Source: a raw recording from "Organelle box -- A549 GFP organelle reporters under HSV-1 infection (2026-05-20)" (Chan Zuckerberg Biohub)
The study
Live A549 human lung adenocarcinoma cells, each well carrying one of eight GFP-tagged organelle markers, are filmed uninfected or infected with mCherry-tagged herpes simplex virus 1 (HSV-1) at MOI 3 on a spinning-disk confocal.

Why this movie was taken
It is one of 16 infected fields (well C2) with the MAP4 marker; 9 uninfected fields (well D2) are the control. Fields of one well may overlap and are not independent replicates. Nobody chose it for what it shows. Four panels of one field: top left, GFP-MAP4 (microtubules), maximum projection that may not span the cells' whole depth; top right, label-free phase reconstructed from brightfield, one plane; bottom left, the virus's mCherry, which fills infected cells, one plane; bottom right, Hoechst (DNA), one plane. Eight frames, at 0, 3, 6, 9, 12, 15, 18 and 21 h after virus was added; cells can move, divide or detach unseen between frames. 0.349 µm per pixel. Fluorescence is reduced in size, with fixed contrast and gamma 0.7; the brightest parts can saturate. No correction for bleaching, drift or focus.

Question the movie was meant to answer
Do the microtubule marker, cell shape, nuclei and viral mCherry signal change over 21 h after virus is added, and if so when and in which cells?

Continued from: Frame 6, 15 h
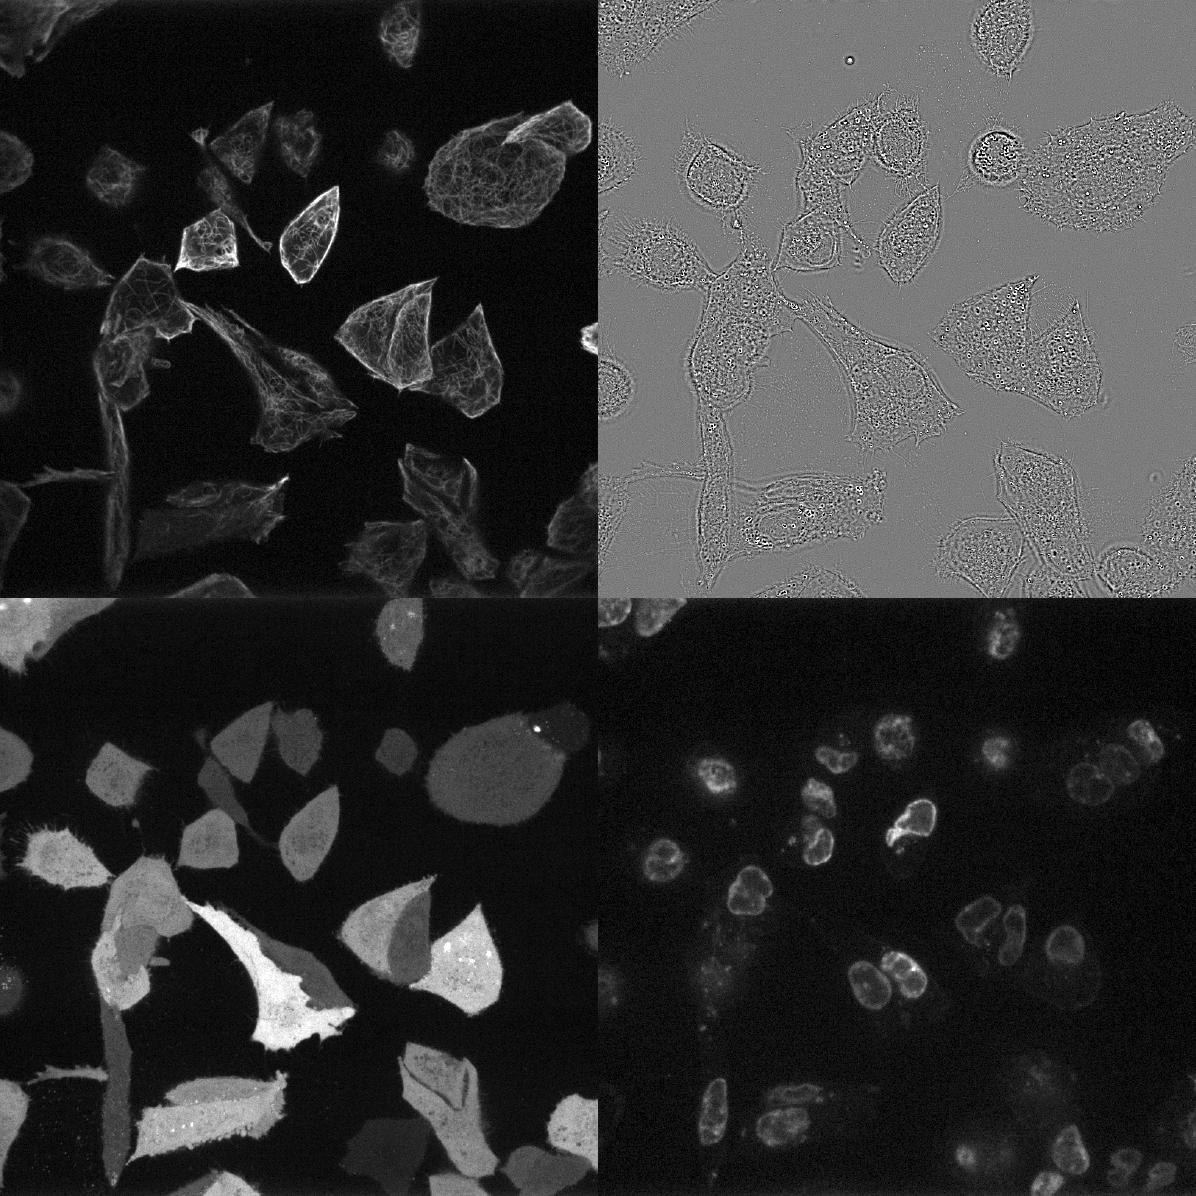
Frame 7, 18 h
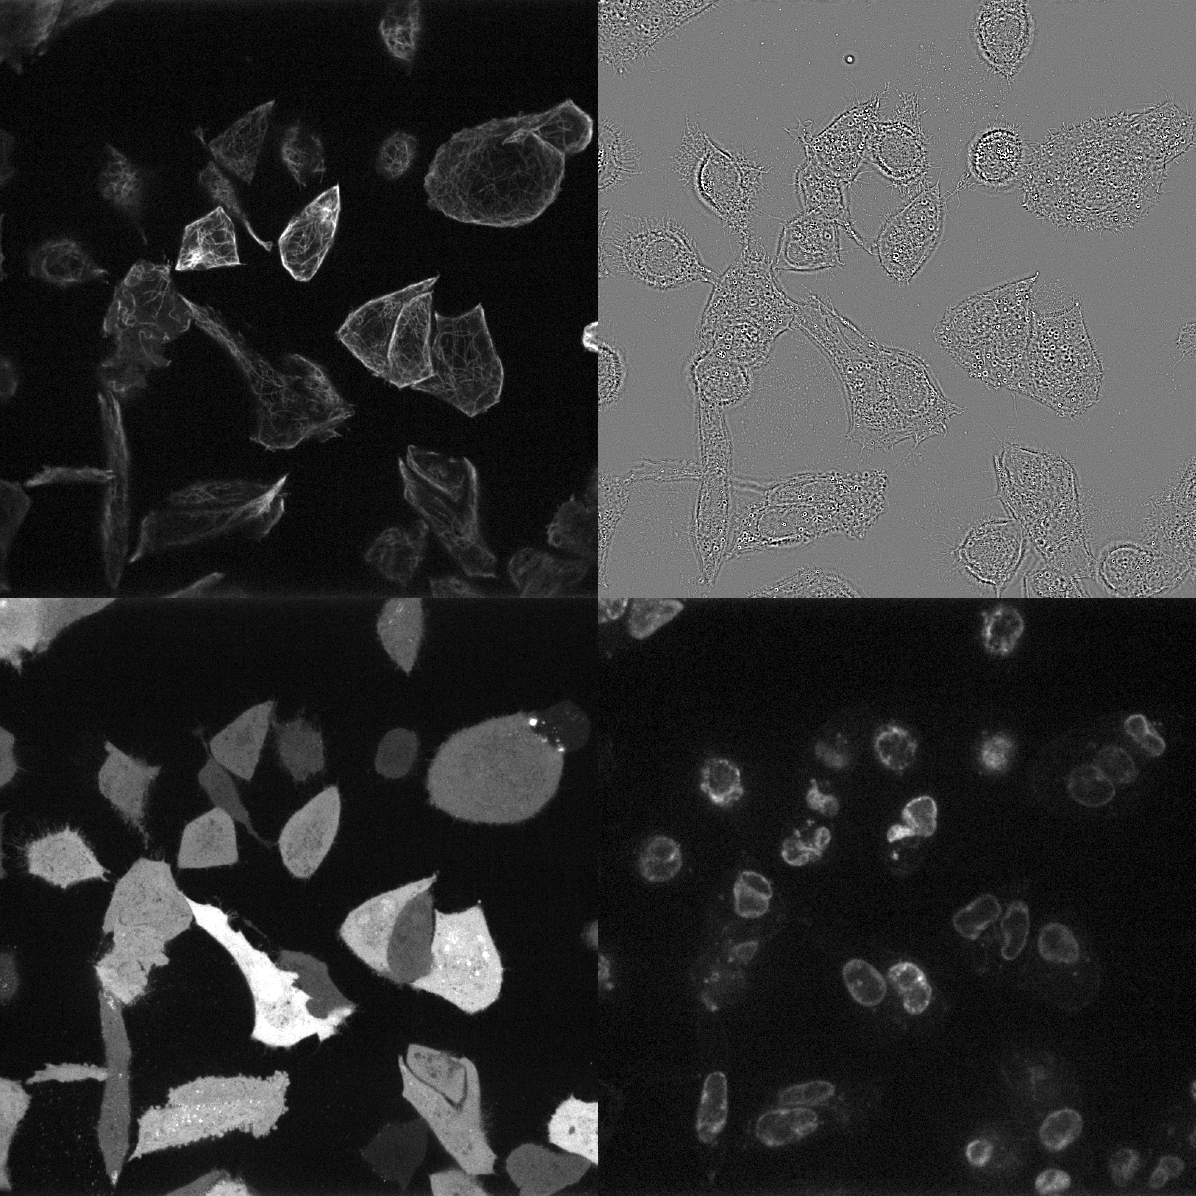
Infected cells are still gaining and losing ground at this late stage, so detachment is neither synchronous nor one-way. The right-hand cell, among the brightest, has spread into the gap beside the central pair, and MAP4-lined filaments extend into the new area, so its adhesion and microtubules still work together. Meanwhile the dimmer partner of the bright elongated cell has withdrawn its long tail and become compact, and the dim cell at lower right has rounded.

MAP4-labelled microtubules are thinning in several other cells. In the left-hand overlapping group, GFP-MAP4 has been reduced to short, wavy filaments above and faint haze below, where phase shows a rounded body. Depolymerisation, marker loss or added thickness could explain this. In the broad lower-left cell bundles are again distinct along the margins and tip, but the interior stays hazy; the clear filaments beside it belong to its upper neighbour, so the loss of inner filaments persists. The broad upper-right cell has stayed flat, yet its dense mesh has opened into sparse filaments inside a bright rim while its mCherry rises further. Rounding cannot explain that thinning, though focus, bleaching or reduced marker supply after viral host shutoff could contribute.

In the upper-left cell and the top cell of the upper island, chromatin has become a beaded rim around a cleared centre, consistent with advanced replication compartments.

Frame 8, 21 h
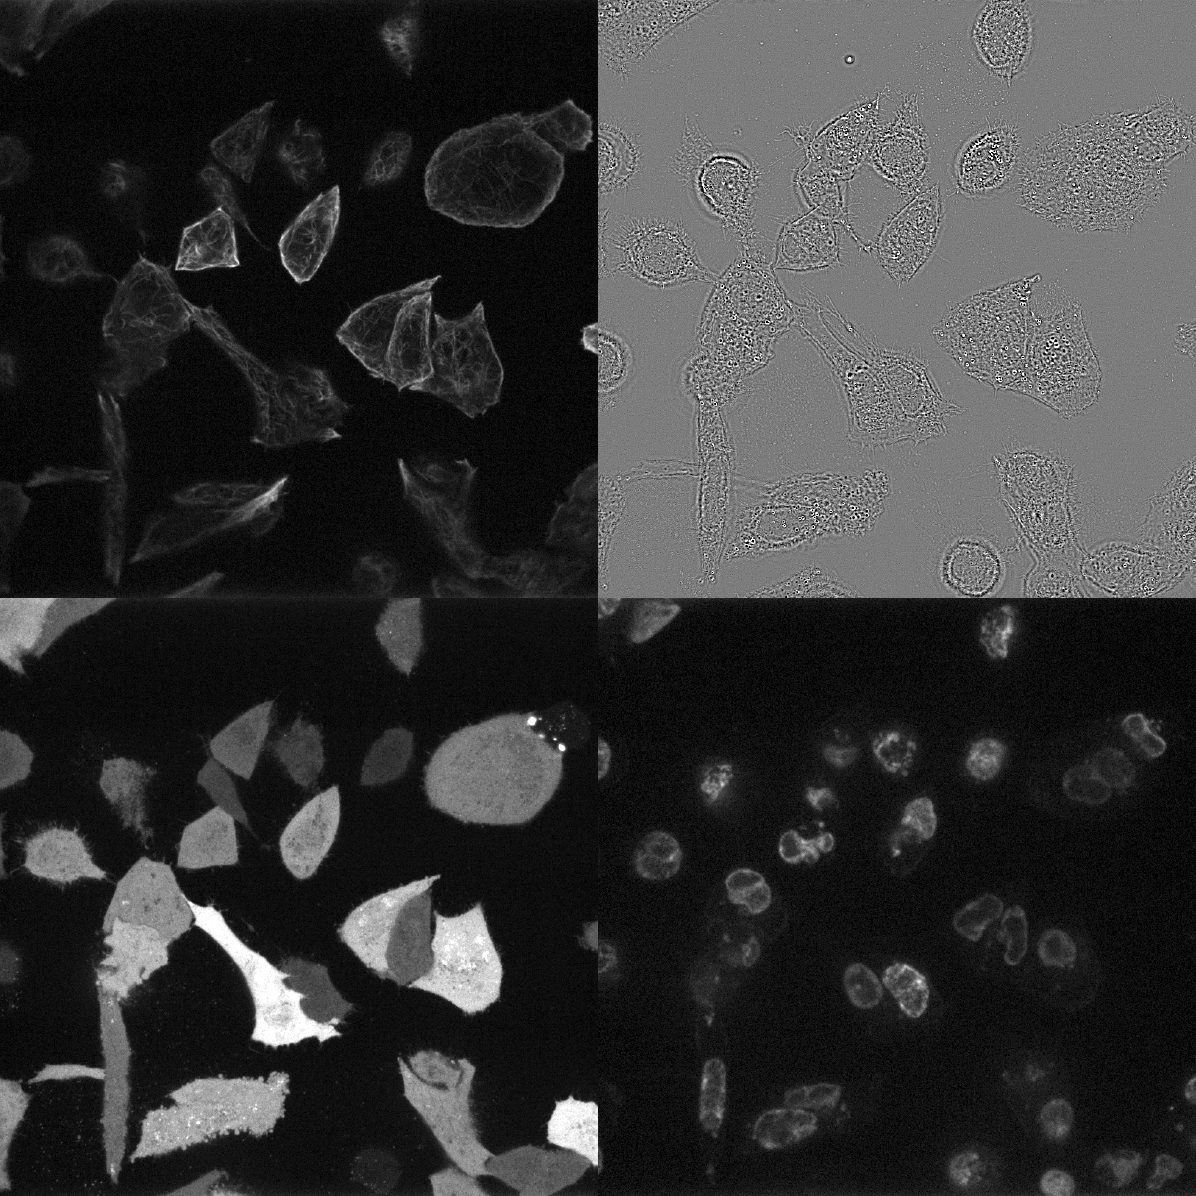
By 21 h infection has led neighbouring cells to different outcomes: a few are failing, while most stay attached, with microtubules that are organised but increasingly faint. The upper-left cell has rounded further, with faint GFP-MAP4. Its beaded chromatin rim now appears as a smaller clumped mass, probably late cytopathic injury, although rounding also moves the nucleus out of plane. Chromatin is beaded or clumped in the top cell of the upper island and the uppermost cell as well. The dim cell at lower right has separated from its neighbour as a sphere with very weak mCherry, through protein loss or defocus.

Other cells recover their shape. The small round cell between the upper island and the broad upper-right cell has respread into a spindle with visible filaments. In the left-hand overlapping group the lower cell's rounded body has flattened, but its GFP-MAP4 stays a filament-poor haze and has dimmed further. Thickness alone therefore does not explain the loss there; depolymerisation or marker loss is more likely. The cell above keeps some curved filaments, fainter than before. The broad upper-right cell is still flat, but only a thin scatter of filaments remains inside its rim.

Across the film, reporter and chromatin clearing tracked each other better than either tracked shape. Microtubules were reorganised first, and the marker then faded in many cells. Uninfected fields show no mCherry, nuclear rims or lasting contraction, which supports a viral cause for those changes; the fading is less certain, because focus varies in the controls and bleaching is uncorrected.

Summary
Microtubules organise A549 cells and carry HSV-1 capsids toward the nucleus, where viral genes are transcribed and DNA is copied. At 0 h the cells were spread, with full GFP-MAP4 arrays, evenly filled nuclei and no mCherry. By 3 h many had contracted and separated while mCherry was barely detectable. By 6 h most expressed it, at very unequal levels, and chromatin in several positive cells had moved to the nuclear rim, probably displaced by replication compartments (as in PMC6832731). The last cells turned positive between 9 and 12 h, through delayed primary infection or spread. In many cells microtubules shifted from centred arrays to looping filaments and rim bundles. From 15 h a few cells rounded while others respread, so the decline was neither synchronous nor one-way, and by 18–21 h chromatin was beaded or clumped in at least three cells, probably late cytopathic injury. GFP-MAP4 also faded: the broad upper-right cell went from a dense mesh at 12 h to sparse filaments inside a rim at 21 h while staying flat, and two left-hand cells lost most inner filaments without regaining them. Viral ICP0 is reported to dismantle microtubules in Vero cells (PMC2882321); here loss was late and partial, and marker loss is not excluded.

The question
Yes for timing, partly for cause. All four readouts change. Shape changes first (3 h), including in mCherry-negative cells; the area covered by MAP4 fell from 55% to 34% of the field by 6 h. Reporter, chromatin and microtubule changes are evident by 6 h, strongest in the early-expressing cells: mCherry-positive cells covered about 5% of cell area at 3 h, 62% at 6 h and 96% at 12 h. The lower-left spindle best shows one order: negative with filled chromatin at 6 h, barely positive and still filled at 9 h, brighter with cleared compartments at 12 h. The central pair's late partner was instead patchy before its reporter was detectable, so the order varies. Microtubule reorganisation matches less well, because the upper-right cell thinned while still negative at 6 h. Late rounding (15–21 h) is confined to some cells. Three uninfected fields showed no mCherry, no rimmed nuclei and no lasting contraction; their sheets closed gaps and gained nuclei, with occasional mitoses. Two other infected fields of this well showed reporter, rimmed nuclei, shrinkage and marker fading as here. This supports a viral cause for reporter, chromatin and contraction, with the caveats that the controls are denser and come from one well. MAP4 fading cannot be attributed firmly, because control focus varied and bleaching is uncorrected. Three-hour gaps hide the order within each step.

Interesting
1. Contraction preceded detectable reporter and partly reversed by 9–12 h. Its absence from the denser uninfected fields favours early viral signalling over handling or light stress. I am confident of the sequence, moderately of a viral origin. Test with density-matched mock and UV-inactivated virus, filmed every few minutes.

2. Touching cells kept sharply different mCherry levels, as in the bright elongated cell and its dim partner from 12 to 21 h. This argues against fusion there and suggests that dose, timing or cell state sets viral output. I am fairly confident that they did not fuse, less so of the cause. Test with labelled input genomes, lineage-independent cell tracking and a dye-transfer or fusion assay.

3. The small cell overlapping the outer edge of the broad upper-right cell had very little diffuse mCherry but bright puncta from 12 h, mostly near their border; its chromatin had cavities by 12 h and a clear rim by 18 h. It may be infected with poor reporter accumulation, or have taken up neighbour material into lysosomes. My confidence in either is low. Test with ICP8 and LAMP1 staining, and by mixing infected cells with marked recipients.

